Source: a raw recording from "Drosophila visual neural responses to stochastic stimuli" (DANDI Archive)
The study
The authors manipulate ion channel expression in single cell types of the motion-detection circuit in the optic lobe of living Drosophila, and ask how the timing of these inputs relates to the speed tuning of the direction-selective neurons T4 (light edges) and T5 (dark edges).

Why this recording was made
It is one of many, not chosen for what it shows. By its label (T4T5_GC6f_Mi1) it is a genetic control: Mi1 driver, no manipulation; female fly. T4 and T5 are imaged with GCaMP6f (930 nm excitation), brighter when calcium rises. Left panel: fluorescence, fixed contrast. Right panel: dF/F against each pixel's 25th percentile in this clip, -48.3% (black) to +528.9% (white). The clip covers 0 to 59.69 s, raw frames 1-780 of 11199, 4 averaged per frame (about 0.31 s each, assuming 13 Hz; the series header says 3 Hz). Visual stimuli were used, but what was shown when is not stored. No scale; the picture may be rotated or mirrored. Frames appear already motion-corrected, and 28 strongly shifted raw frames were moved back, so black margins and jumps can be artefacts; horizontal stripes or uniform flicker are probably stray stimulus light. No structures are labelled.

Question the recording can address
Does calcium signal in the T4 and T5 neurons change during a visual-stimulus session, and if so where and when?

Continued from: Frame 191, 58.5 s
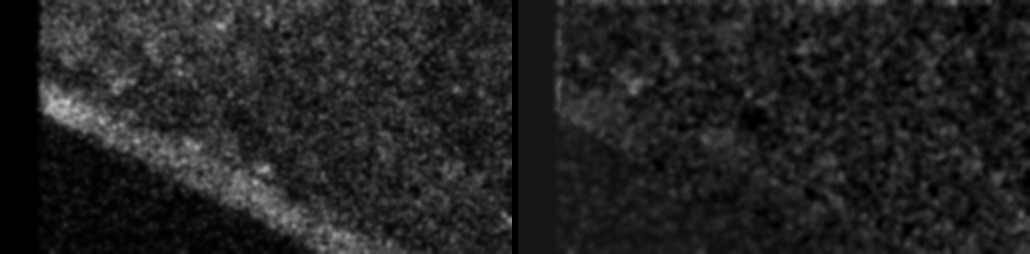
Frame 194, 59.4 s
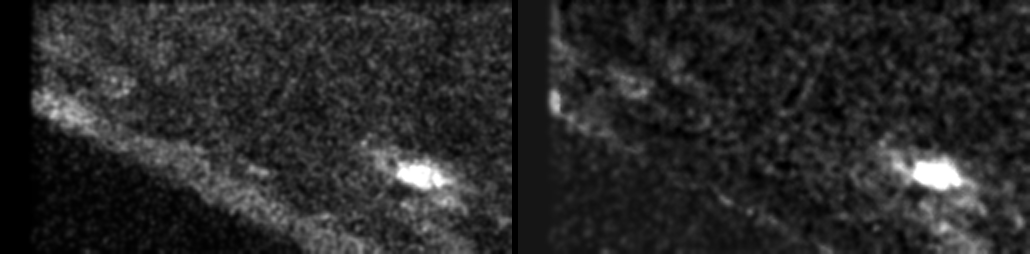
The fifth calcium wave turns strong within about 0.6 s, as T4/T5 terminals away from the border band brighten to the top of the dF/F scale. A faint forked patch at 58.8 s becomes a branched arbor with a near-maximal swelling and a second oblique strand at 59.1 s, then one compact, saturated patch with ragged fringes at 59.4 s. It starts where the first and second waves started and moves away along their route, so these are probably the same columns and the same direction-specific layer, driven again by an edge moving the same way. Rising stray display light makes a light edge, and so T4, the likelier drive. The patch moves much further than the bead, and the starting site is already decaying at 59.4 s.

The thin dF/F line along the band's edge comes with a small shift of the frame. One end of the band and the small ragged patch near it keep a modest, sustained rise for about a second, while the rest of the band remains near rest. Slight changes in focus could affect the fine shapes, but not produce an ordered advance from the same starting place.

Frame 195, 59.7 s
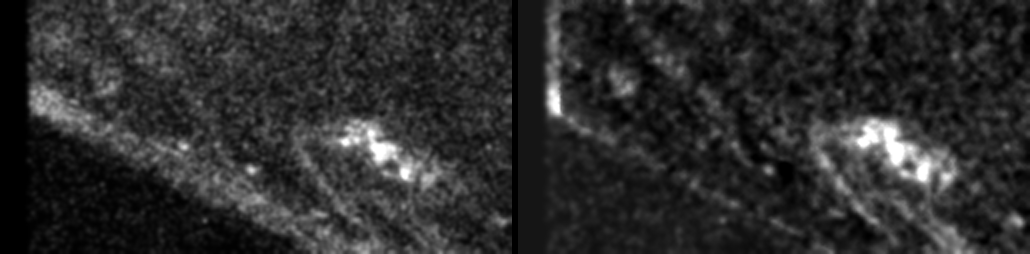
The wave advances another step through the T4/T5 terminals, which now resolve into a chain of varicosities with thin neurites running from its near end toward the border band. The chain lies roughly parallel to the band, on the route of the first wave. The neurites coincide with faint ones present at rest, so they are probably axons of the active columns filling with calcium. The site that was saturated at 59.4 s dims while its neighbours along the route rise, as expected when an edge passes from column to column.

The bead and punctum beside the band are sharp, much as they were at rest from 52 to 56 s, when no such arbor was bright. The frame is displaced sideways, but its blank margin is displaced equally, so the jump was probably added by motion correction. This combination favours calcium over a change in depth, although a slightly tilted plane is not excluded.

Only one end of the band is raised. In the first wave the rest of the band lit up only after the patch had passed this point, so its silence here does not count against T4 activity. The clip ends with the wave in mid-course.

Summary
T4 and T5 neurons compare time-shifted light- and dark-edge signals from neighbouring columns. From other work, T4 dendrites lie in medulla layer 10 and T5 dendrites in the first lobula layer (PMC6338461), and their axons end in direction-specific, retinotopic lobula-plate layers (PMC5582866). A moving edge should therefore light neighbouring terminals in turn.

That is probably what happens here. Between quiet periods, five calcium waves begin near 10.8, 22.8, 33, 45 and 58.8 s. In each, a bright patch moves steadily through the neuropil; the four complete waves cross the field in about 2 to 3 s and decay behind the front within about a second. The first, second and fifth run one way; the third and fourth run the opposite way, along a neighbouring strip. Stray display light outside the tissue rises with the first, third and fifth waves and falls with the second and fourth, so these are probably light and dark edges. The border band roughly doubles its fluorescence in the first and third, with hot stretches moving along it, and is nearly silent in the second and fourth. Thin neurites link it to the patch.

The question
Yes, with good confidence: calcium signal changes strongly in the neuropil in all five waves and in the band mainly in the first (12.0–13.2 s) and third (33.5–34.8 s). Movement does not explain them. The frames jump sideways at times, partly through motion correction, and at 23.1–23.4 s the anatomy is hard to match. In most wave frames, though, the resting anatomy fits as well as in quiet ones, and active neurites such as those at 12.0, 34.8 and 59.7 s lie where faint ones exist at rest. Another control fly has almost the same time course, so a shared stimulus drives the waves. The stimulus record is missing, so edge direction, speed and speed tuning remain unknown.

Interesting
1. Opposite sweeps use different strips. The first and second waves share one strip, and the third and fourth share its neighbour in reversed order (11.7 against 34.2 s). These are probably two lobula-plate layers for opposite directions, each receiving both T4 and T5. I am fairly confident; layer markers and known edge directions would test it.

2. The band answers light, not dark. It lights strongly at 12.9 and 33.8 s but barely at 23.7 and 45.8 s, apart from a modest middle stretch at 24.6–24.9 and 46.2–47.1 s. It probably holds T4 dendrites in medulla layer 10, and the linking neurites are T4 axons. Confidence is moderate; a T4-only driver would test it.

3. The band's middle and its neurites brighten again at 36.9–38.5 s, after the third wave has passed. They may view the last part of the screen the edge reaches, or respond to another feature of the stimulus. Confidence in calcium is fair, in the cause low. Receptive-field mapping would separate these. All times assume 13 Hz; at the header's 3 Hz they would be about four times longer.

